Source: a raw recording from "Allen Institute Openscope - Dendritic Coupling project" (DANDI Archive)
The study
Awake, head-fixed mice, free to run on a wheel, watched Gabor-patch sequences and natural movies they had been habituated to, whose patterns were violated in later sessions. A dual-beam two-photon mesoscope recorded two depths of a visual cortical area at once, to ask whether coupling between apical dendrites and cell bodies depends on how well visual input matches predictions.

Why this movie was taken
It is one recording of many, not chosen for what it shows, and may be uneventful. Male mouse 635489 (Cux2-CreERT2;Camk2a-tTA;Ai93, 160 days old), posteromedial visual area (PM); GCaMP6f in layer 2/3 pyramidal neurons brightens as calcium rises with activity. Left: nominal depth 43 µm, aimed at apical dendrites (may include upper somata). Right: 175 µm, aimed at cell bodies. Bright cells can ghost at the same spot in the other panel. The clip lasts 50.18 s (160 frames, each averaging 3 raw frames taken at 9.5 Hz, about 0.31 s), so brief events are blurred. Gabor sequences repeat every 1.5 s throughout; violations at 7.8-10.5, 22.8-27.0 and 42.4-46.6 s. Recorded running speed is 0 throughout. Motion-corrected and denoised by the authors; fixed contrast set separately per panel, gamma 0.7. Scale not recorded; view may be rotated or mirrored.

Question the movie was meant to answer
How does calcium activity at each depth behave during regular and pattern-violating sequences, and is it related between depths?

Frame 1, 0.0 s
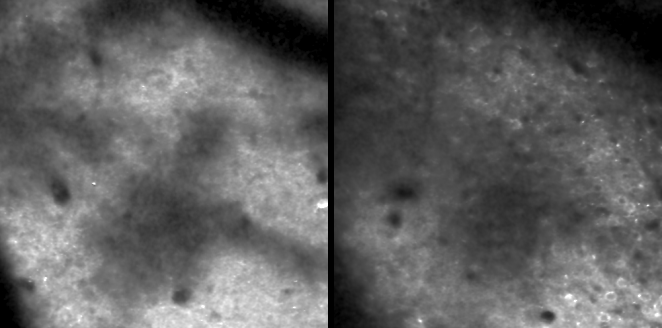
Layer 2/3 pyramidal neurons of area PM are being filmed at two levels: near 175 µm, where their cell bodies lie, and near 43 µm, in layer 1, where their apical tufts spread. In such neurons, feedforward input largely reaches basal and proximal dendrites, while feedback from higher areas and thalamus targets the tuft. Somatic spikes can propagate back into the tuft, and strong tuft input can trigger local dendritic calcium events. Predictive-processing models propose that these inputs are compared, so breaking a learned Gabor sequence might change how strongly tuft and soma are coupled.

At the start the mouse is still and the sequence is regular. The shallow neuropil glows diffusely, as expected from densely interwoven, mostly unresolved GCaMP6f-filled processes. One compact, very bright structure at its edge has a short extension, so it may be an active dendrite or upper soma. Deeper, some neurons appear as rings because the indicator is largely excluded from the nucleus, among bright puncta that are probably dendrites cut in cross-section. Blood vessels contain no indicator and leave dark holes and broad shadows, hiding part of the population. One frame cannot separate activity from expression level, so this is only a baseline.

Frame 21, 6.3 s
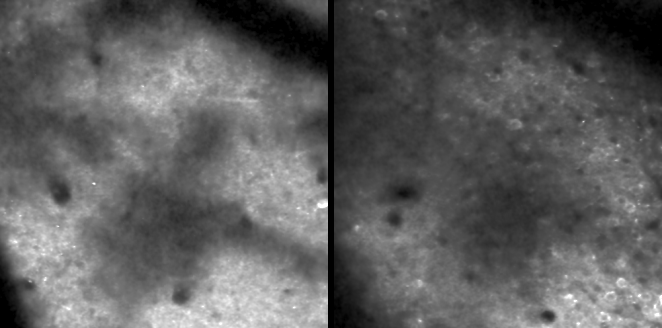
Layer 2/3 neurons fire sparsely and mostly out of step during the regular sequence, but one deep cell and layer 1 processes flare together. At 0.3-0.6 s a compact source at the deep field border brightens strongly, and in the same frames layer 1 lights up in a short process beside that position and in a punctum well away from it. Layer 1 stays unchanged exactly above the deep source, so a ghost is unlikely; a burst shared by a soma and its own tuft would produce this, though no connection is visible.

Other deep cells take turns: a ring-shaped soma at 1.6-1.9 s, a compact source from 4.1 s, peaking at 4.7 s and gone by 6.3 s, a cell beside the vessels from 5.4 s, and one at the field edge now. A beaded neurite in the soma layer also brightens at 4.4-4.7 s, probably a basal dendrite or axon.

In layer 1, a thin, straight process flares at 3.8-4.1 s and fades. It may be a tuft branch, but its alignment with the probable scan axis makes an artefact possible. No violation has occurred, so this is baseline.

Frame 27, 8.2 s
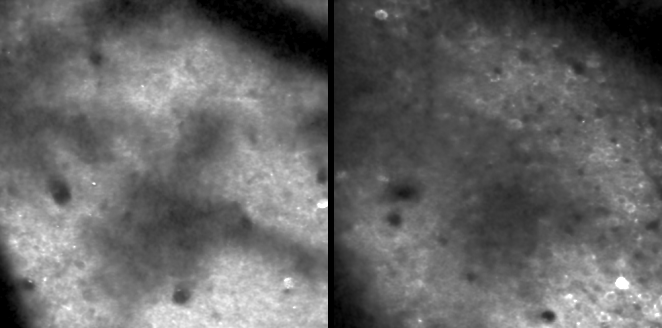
A layer 2/3 neuron fires strongly just after the first violation begins at 7.8 s. At the deeper level, a soma that had kept a clear ring through 7.9 s becomes a solid, saturated disc by 8.2 s. A rise this steep probably reflects a burst of several spikes flooding the cell body with calcium. A second ring-shaped soma, far across the field, brightens in the same frame, and faint sources appear near the vessels. Most neighbours stay unchanged, so this is a sparse response, if it is one. Another deep cell flared at 6.9-7.3 s and faded by 7.6 s, before the violation, so spontaneous firing could also explain the timing.

The new spot in layer 1 lies over the bursting soma and is probably its ghost, not tuft activity. The tuft neuropil rises by about 3% from 6.3 to 8.2 s, its highest level so far, and the deep background rises with it. That climb had begun before the violation. A shared arousal or visual response could cause it, but so could laser power, blood flow or brain movement acting on both depths. Repeated violations are needed to test a link.

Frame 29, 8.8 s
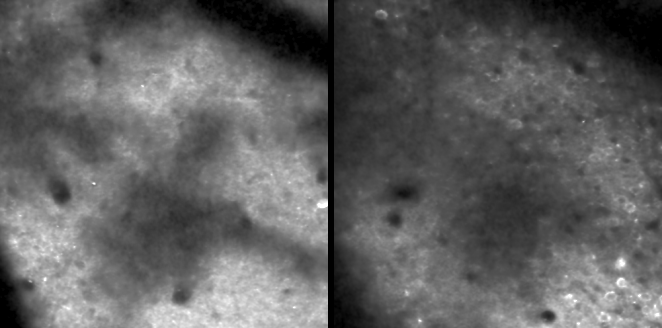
The bursting layer 2/3 neuron has stopped or sharply slowed its firing and is clearing its calcium, while a close neighbour becomes active. The saturated soma shrinks slightly by 8.5 s and is a bright ring again by 8.8 s, still above its earlier level. A fall within about 0.6 s fits a short burst followed by calcium extrusion and buffering, reported by the fast GCaMP6f. The dark nucleus returns with it, so the solid disc was probably partly display saturation and glare from the cytoplasm.

The neighbour, faint at 8.2 s, strengthens at 8.5 s and stays bright at 8.8 s. It may be a soma cut off-centre or a thick dendrite. The distant ring-shaped soma peaks near 8.5 s and then dims. Active cells thus take turns during the violation, much as at baseline.

In layer 1, the matching spot weakens and disappears along with the soma's signal, supporting a ghost. The small rise in background at both depths is also over by 8.8 s, although the violation continues, so it was a passing fluctuation rather than a state held through the unexpected sequence.

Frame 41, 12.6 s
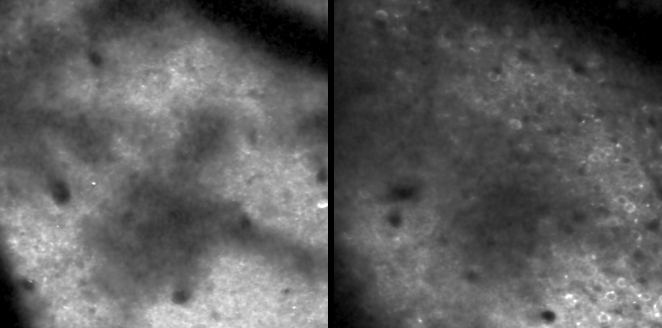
Layer 2/3 neurons keep firing in brief, separate bursts through the rest of the violation and after it ends at 10.5 s, so the activity is not confined to the unexpected sequence. The strongly active neighbour of the first bursting soma falls to a diffuse glow by 9.5 s, fitting a short burst followed by calcium clearance; that blurred remnant suggests its body lies partly out of the focal plane. The ring-shaped soma returns more slowly toward its earlier level. Another nearby source is bright at 9.5 s and gone by 10.1 s.

Once regular sequences resume, a lobed source in another cluster of cells begins to brighten at 11.4 s, peaks near 12.0 s and has almost vanished by 12.6 s. It may be part of a soma around its dark nucleus, or adjoining dendrites. A compact spot beside the ring-shaped soma also flares at 12.0 s.

At 9.2 s the deep border source that flared at 0.3-0.6 s rises weakly, and so does the layer 1 punctum that flared with it, while the nearer layer 1 process does not. That hints at the same soma-tuft pairing at lower strength. The straight process has faded, and neither depth shows a population-wide change.

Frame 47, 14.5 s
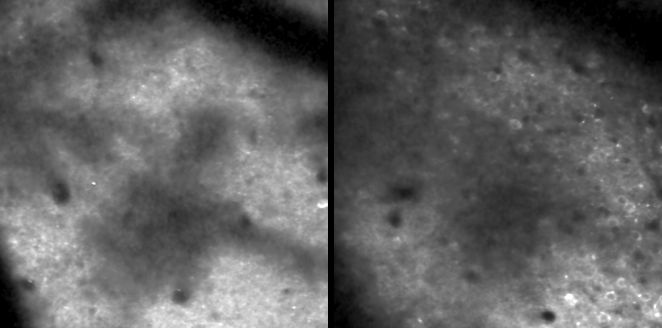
Several layer 2/3 neurons fire close together while the regular sequence plays, so loosely grouped activity does not require a violation. At the deeper level, a compact source in the upper cell cluster rises from 13.3 s, peaks at 13.6 s and fades by 13.9 s. At 13.9 s three others are bright: a patchy source in the vessel shadow, a ring-shaped soma beside a vessel, and a cell at the field edge. The first two fall back by 14.2 s, while the edge cell takes until about 14.5 s, perhaps because it fired more spikes. Their near-coincidence could reflect a shared response to one Gabor image, a brief cortical state change or chance. In the densest cluster, one cell is clearly brighter at 14.5 s than at 12.6 s, while a ring-shaped neighbour has dimmed.

In layer 1, a small punctum is bright from 13.3 to 13.9 s with no obvious matching deep flare, so it may be a local tuft event, although its parent cell is unknown. The surrounding neuropil stays steady.

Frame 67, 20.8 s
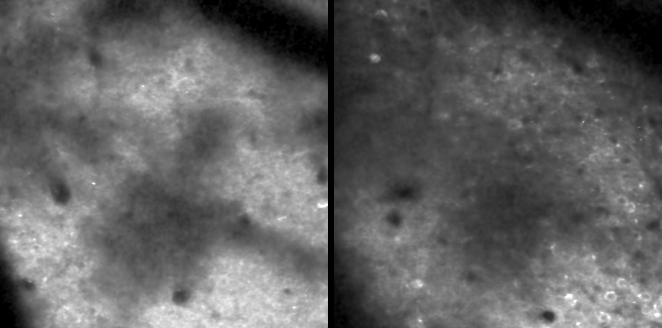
Layer 2/3 neurons keep taking turns through more than six seconds of regular sequence, and two groups of processes light up with them, so none of this needs a violation. At 17.0-17.4 s the beaded neurite in the soma layer flares far more strongly than at 4.7 s, along its whole visible length. Fainter strands and puncta on the same flank brighten with it while the rest of the field is unchanged, which fits several branches of one cell better than a focus shift.

At 18.0-18.3 s the deep border source flares together with the same two displaced layer 1 spots as at 0.3-0.6 s. This repetition strengthens the idea of one soma and its own tuft, sharing a burst by back-propagation or common drive.

Elsewhere, a ring-shaped soma bordering the upper cluster is bright at 15.5 s, two cells fire near 16 s, and another only at 18.6 s. The compact source active near 4.7 s is raised at 17.7 s and strong at 19.6-19.9 s, so the same cells recur. At 20.8 s two widely separated cells are newly bright.

In layer 1, an oblique process glows at 20.8 s without an obvious deep partner.

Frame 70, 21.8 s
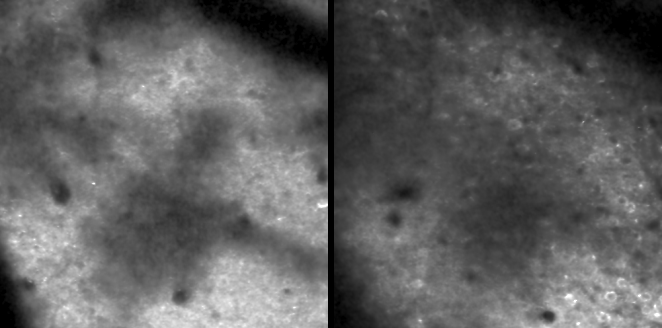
The layer 2/3 neurons that were active at 20.8 s clear their calcium while another cell takes over, still during the regular sequence. At the deeper level, the isolated cell on the dim, vessel-shadowed side is weaker at 21.1 s and lost in the background by 21.5 s. The other cell, far across the field, also falls close to its earlier level by then. Such quick decay fits brief bursts followed by calcium buffering and extrusion. Single spikes would probably be missed: in this mouse line, imaging at population scale often detected fewer than one in ten (PMC8060029). At the border of the densest cluster, an irregular source is faint at 20.8 s, peaks at 21.1 s and is nearly back down by 21.8 s. It may be a branching dendrite or a soma cut off-centre.

In layer 1, the oblique process shrinks to a small punctum, so its glow was a passing event, probably calcium in a tuft branch. Its timing overlaps the deep cells' activity, but their positions differ and no connection is visible. The surrounding neuropil stays close to its usual level, giving a quiet baseline before the violation at 22.8 s.

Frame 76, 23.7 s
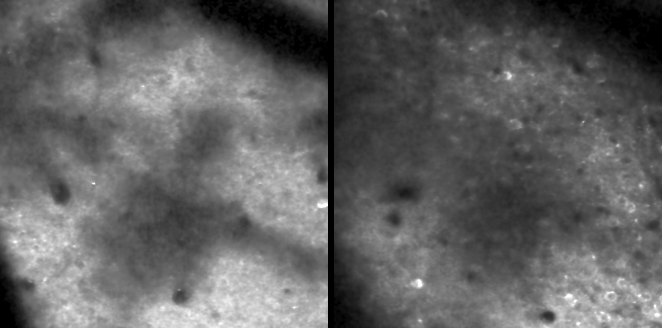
Two layer 2/3 neurons fire strongly about 0.9 s into the second violation, but both have fired before, which weakens any simple "surprise" reading. At the deeper level, a soma away from the dense clusters brightens at 22.1 s, stays raised until 22.7 s, dims at 23.0-23.4 s, then flares at 23.7 s. The dip suggests two bursts, with calcium partly cleared between them. The same cell flared at 2.8, 7.3, 16.1 and 20.8 s, and all six peaks fall roughly 0.8-1.0 s after a sequence begins. It may therefore prefer one image late in the regular sequence; with few bursts, and one cell picked from many, chance remains possible.

In the upper cluster, a cell that also fired at 18.6 s goes from near baseline to very bright in a single frame at 23.7 s. Its timing fits a violation response, but also spontaneous bursts.

In layer 1, neither flare has an obvious counterpart. The neuropil edges up by about 1% from 22.7 to 23.7 s, in step with the deep background, which could be a weak shared response or a change in brightness common to both depths.

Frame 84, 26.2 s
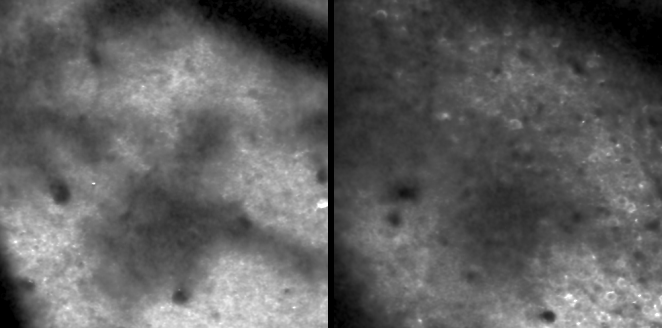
A third layer 2/3 neuron fires a strong burst during the second violation as the two cells active at 23.7 s fall silent. At the deeper level, a soma near a vessel at the border of the densest cluster rises at 24.0 s, becomes a bright, filled disc at 24.3 s, halves by 24.6 s and is near baseline by 24.9 s. The three bursts in under a second are a loose cluster early in the violation, though similar grouping occurred near 13.9 s in regular sequences.

The isolated soma dims sharply by 24.0 s, and the upper-cluster cell sinks into its surroundings by 24.3 s, so none of them sustains a response. The isolated soma shows no flare at 25.2 s, one sequence period later; its preferred image may have been replaced, or the apparent timing preference may be chance.

Later, a cell at the field edge is bright at 25.6-25.9 s, and the compact source beside the vessel shadow, active several times before, fires again at 25.9-26.2 s.

In layer 1, no burst has a clear tuft counterpart. The background at both depths peaks at 24.0 s, almost 2% above its pre-violation level, and has mostly fallen back by 24.3 s.

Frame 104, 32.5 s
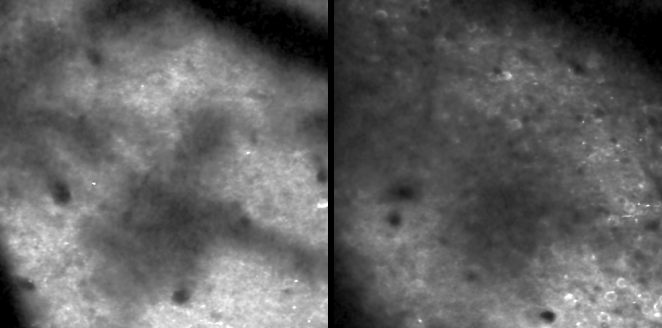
A thin neurite in the soma layer undergoes an intense calcium event about 3 s after the second violation ended at 27.0 s. It lights up along its length at 30.0-30.3 s and has faded to beads by 31.6 s, while nearby ring-shaped somata do not flare. This is the third and strongest such event, after 4.7 and 17.4 s, so the neurite is repeatedly active. Fainter strands and puncta on the same flank brighten again while the rest of the field keeps its detail, which argues against a focus shift. They may be basal dendrites or axon branches of one cell whose body lies outside the view. Some steady beads may be a ghost of the bright layer 1 structure, but that structure hardly brightens with the flare.

In layer 1, a spot over the neurite is probably its ghost. A separate punctum far from it also rises, as it did at 17.4 s, and could be a tuft branch of the same cell.

Among the deep cells, the upper-cluster border source falls quiet by 27 s and flickers at 29.0 s; others fire at 27.1 and 28.4 s. The recurrent upper-cluster cell brightens again from 31.9 s. Broad tuft neuropil shows no rebound after the violation.

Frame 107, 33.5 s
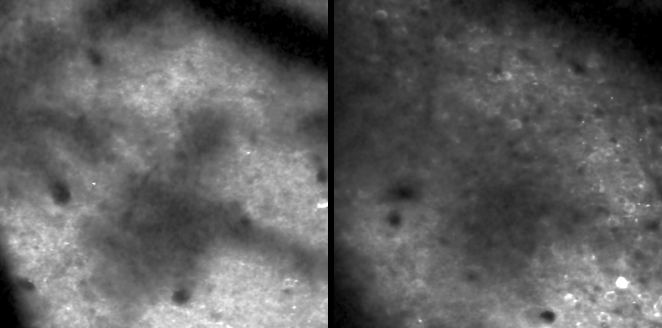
The layer 2/3 neuron that burst at 8.2 s, just after the first violation began, fires another strong burst about six seconds after the second violation ended. The same cell thus reaches saturation during a violation and during regular sequences, which argues against a response specific to surprise. Its soma is an ordinary ring at 32.5 s, a brighter one at 32.8 s and a saturated disc by 33.1 s, still at full brightness at 33.5 s. This stepped rise and plateau suggest repeated spikes adding calcium faster than the cell clears it, although saturation hides the peak. Adjacent ring-shaped somata barely change, and the close neighbour that followed it at 8.5 s stays dim this time, so the drive is cell-specific.

The recurrent upper-cluster cell peaks at 32.8 s and is nearly back to baseline by 33.5 s, while a small source above the ring-shaped group brightens at 33.1 s. The beaded neurite has a weak rise at 32.8 s.

In layer 1, a faint ring-like mark lies over the bursting soma and is probably a ghost. A punctum beside it rises with the neurite at 32.5-33.1 s, as in the neurite's stronger events, so it is not simply part of that ghost.

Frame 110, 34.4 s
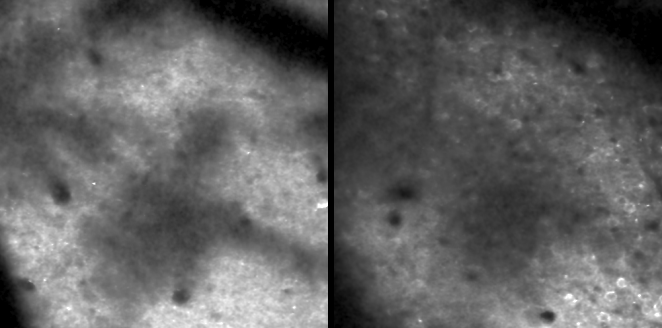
The strongly bursting layer 2/3 neuron in the densest cluster stops or sharply slows its firing and begins clearing its calcium, while regular sequences continue. Its soma is still a saturated disc at 33.8 s, only slightly smaller, then a bright ring around a dark nucleus by 34.1 s and a little dimmer at 34.4 s. It is saturated for three frames, compared with two in this same cell's burst at 8.2 s, so it probably fired for longer, though saturation hides which burst was larger. The apparent suddenness of its fall is partly the display ceiling, which hides the early decay. Neighbouring somata do not take over, unlike at 8.5-8.8 s. A small source above the ring-shaped group, raised at 33.5 s, is gone by 33.8 s.

In layer 1, the matching ring-like mark fades as the soma dims, supporting a ghost. A tiny punctum appears far from it by 34.1-34.4 s with no obvious deep counterpart, possibly a tuft branch. The surrounding neuropil shows only small fluctuations.

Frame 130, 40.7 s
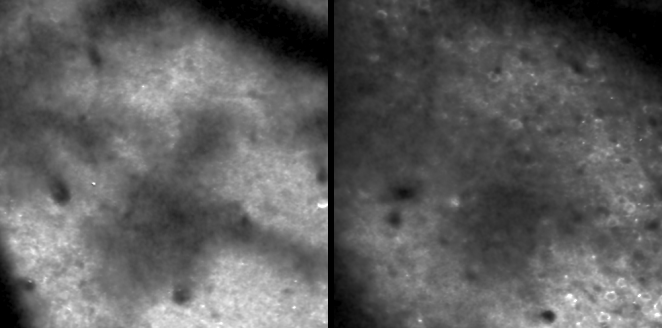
Layer 2/3 neurons stay sparse through most of six more seconds of regular sequence, then several fire close together before the third violation at 42.4 s. At 38.8-39.1 s the beaded neurite lights up along its length a fourth time, again with strands and puncta on the same flank and the distant layer 1 punctum, supporting repeated activity in one cell's branches. The recurrent upper-cluster cell and two weaker sources rise at about the same time, so a brief shared drive is possible.

A soma below the upper cluster, which fired modestly near 16 s, shows a small rise at 38.2 s, then a strong burst at 39.4-39.8 s that is almost cleared by 40.7 s. At 40.4-40.7 s another source, probably a soma partly out of focus, glows at the edge of the vessel shadow.

In layer 1, a small process flares at 36.0-36.3 s with no clear deep partner, possibly a local tuft event. The strong somatic burst at 39.8 s has no distinct signal there. Background at both depths is raised until about 38.8 s and has fallen by about 2% at 40.7 s, so the baseline before the violation is already shifting.

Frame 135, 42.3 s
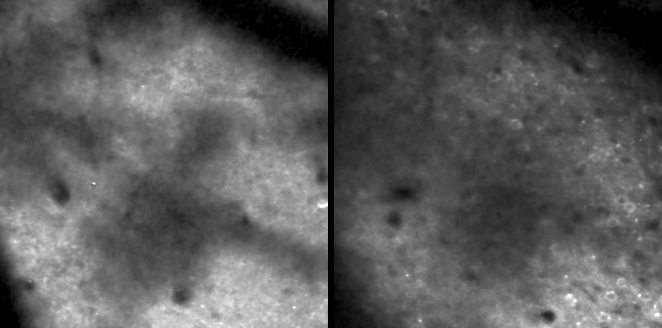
Layer 2/3 neurons enter one of the quietest stretches so far just before the third violation, due at 42.4 s. At the deeper level, the blurred source beside the vessel shadow is bright at 40.7 s but almost lost in the background by 41.0 s, while nearby structures keep their sharpness, so a focus shift is unlikely. So rapid a loss fits a brief burst whose calcium was quickly buffered and extruded. No other soma then flares strongly; only a tiny punctum in the dimmer region beyond the vessel shadow brightens by 42.0-42.3 s, possibly a dendrite cut across.

In layer 1, no separate branch event stands out, and the thin, straight process stays at its resting contrast. The broad tuft neuropil keeps dimming and is about 3.5% below its 38.8 s level by 42.3 s, with the deep background falling in step. Less network activity or lower arousal could produce this while the mouse sits still, but changes in laser power, blood flow or depth would affect both planes alike. Either way, neither depth shows a rise in anticipation of the violation.

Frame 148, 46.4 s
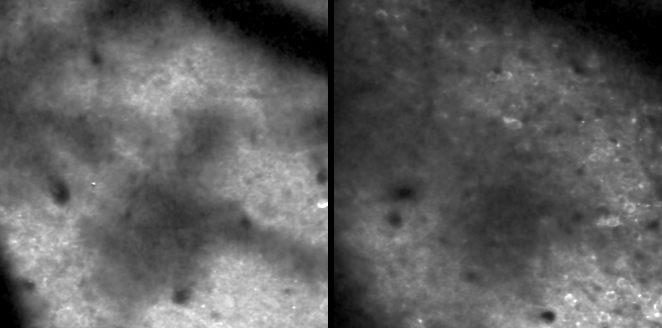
Layer 2/3 neurons stay mostly quiet after the third violation begins at 42.4 s, with the clearest calcium rises coming only near its end. At the deeper level, the small punctum beyond the vessel shadow is gone by 42.9 s, and small sources near two dark holes and at the field edge are bright only at 44.2 s. An irregular structure below a ring-shaped soma creeps up slightly from 43-45 s, then jumps at 46.1 s and is already a little weaker at 46.4 s. The jump suggests a burst after weak activity; the structure could be a soma cut off-centre or a branching dendrite. A compact source touching another ring-shaped soma lights up at 46.1-46.4 s, probably a fresh burst.

These events come almost 4 s into the violation, whereas strong flares followed the first two onsets within a second, so no consistent onset response appears.

In layer 1, neither late deep signal has a clear counterpart. Background at both depths is at its lowest so far around 43.6 s, then recovers by 46.4 s. This is the opposite of the brief rises after the first two onsets, so the background does not respond consistently either.

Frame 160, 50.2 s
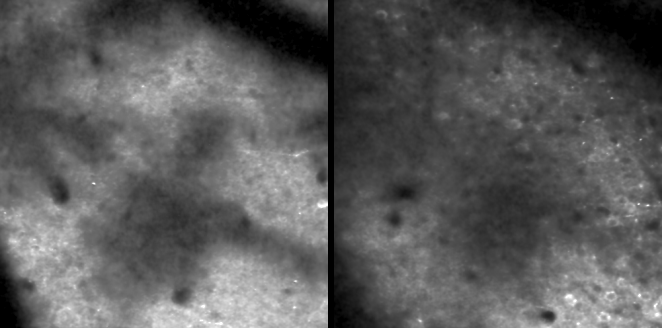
A layer 2/3 neuron fires a strong burst about 1 s after the third violation ends at 46.6 s, so large somatic events again follow the return to regular sequences. The irregular structure noted earlier includes an oval, ring-like soma, visible at 47.0 s. That soma saturates at 47.7-48.0 s, dims by 48.3 s and is faint by 50.2 s, as calcium is buffered and extruded, with no clear layer 1 counterpart.

At 46.7-47.0 s the deep border source flares, but the layer 1 spots that joined it at 0.3 and 18.0 s stay flat. If this is the same cell, its soma and tuft are not always active together; a weaker burst may fail to invade the tuft, or a close neighbour may have fired.

From 48.3 s the beaded neurite lights up a fifth time, joined again by the distant layer 1 punctum. The repeated, local pattern, with other cells keeping their detail, supports real activity over focal drift.

In layer 1, a forked process flares at 49.5-49.9 s and fades by 50.2 s, probably a tuft branch. No consistent violation response is visible, and soma-tuft pairing is suggested for only a few sources.

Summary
Layer 2/3 pyramidal neurons integrate inputs reaching their basal and proximal dendrites with feedback to their layer 1 tufts. GCaMP6f reports the calcium that follows spikes or strong dendritic input. In this still mouse, activity was sparse: single somata fired brief bursts, mostly in turn, and several fired repeatedly. Strong bursts came soon after the first two violations began (8.2, 23.7 and 24.3 s), but also during regular sequences (33.1-33.8, 39.8 and 47.7-48.0 s). The cell that burst at 8.2 s is the one that burst at 33.1-33.8 s. Somata usually returned to bright rings or near baseline within about 0.5-2 s. The third violation drew only late, modest rises near 46.1-46.4 s.

A beaded neurite in the soma layer flared five times, peaking at 4.7, 17.4, 30.3, 39.1 and 48.6 s, never during a violation. Nearby strands joined in while the rest of the field kept its detail, so repeated activity fits better than drift. Layer 1 had transient signals in probable tuft branches (20.8, 36.3 and 49.5 s). Spots over the deep soma bursting at 8.2 and 33.5 s were probably ghosts.

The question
The movie answers this partly. At soma depth, activity is sparse in both conditions, and no cell responds to all three violations. In layer 1, the background varied by about 2-3% around its mean: brief peaks followed the first two onsets (8.2 and 24.0 s), but it was lowest during the third violation. The deep background followed it closely (correlation 0.94). Two other recordings of this mouse, one without violations, and one of another mouse show similar covariation (0.88-0.89), so it is not specific to violations; shared brain state, laser power, blood flow and movement cannot be separated here.

More specific pairing is suggestive. A deep source at the field border flared with displaced layer 1 spots at 0.3 and 18.0 s, and weakly with one of them at 9.2 s, but without them at 47.0 s. A layer 1 punctum away from the neurite rose with it repeatedly. These are not same-spot ghosts, but no dendrite was traced. Three violations, display saturation and missed single spikes (PMC8060029) mean weak or cell-specific effects cannot be excluded.

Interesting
First, the border source and its layer 1 partners may be one neuron whose soma and tuft usually, but not always, fire together. In layer 5 cells of mouse visual cortex, tuft and soma signals are highly coupled, yet events become rarer from soma to tuft (PMC6974354). Confidence is moderate for the repeated coincidence, low for a shared cell; the 47.0 s flare might be a neighbour. A volume scan tracing the apical dendrite, with many more events, would test it.

Second, the neurite's five events could be bursts in basal dendrites or axon branches of a cell outside the view. Confidence is high that the signal recurs, low on its identity; shifting the field to find its soma would settle this.

Third, a soma away from the dense clusters peaked at 2.8, 7.3, 16.1, 20.8, 22.1 and 23.7 s, each roughly 0.8-1.0 s after a sequence began. It may prefer one late image, but it skipped most sequences and was picked from about 29 sources, so confidence is low. Aligning its fluorescence to image identity over many trials would test this.

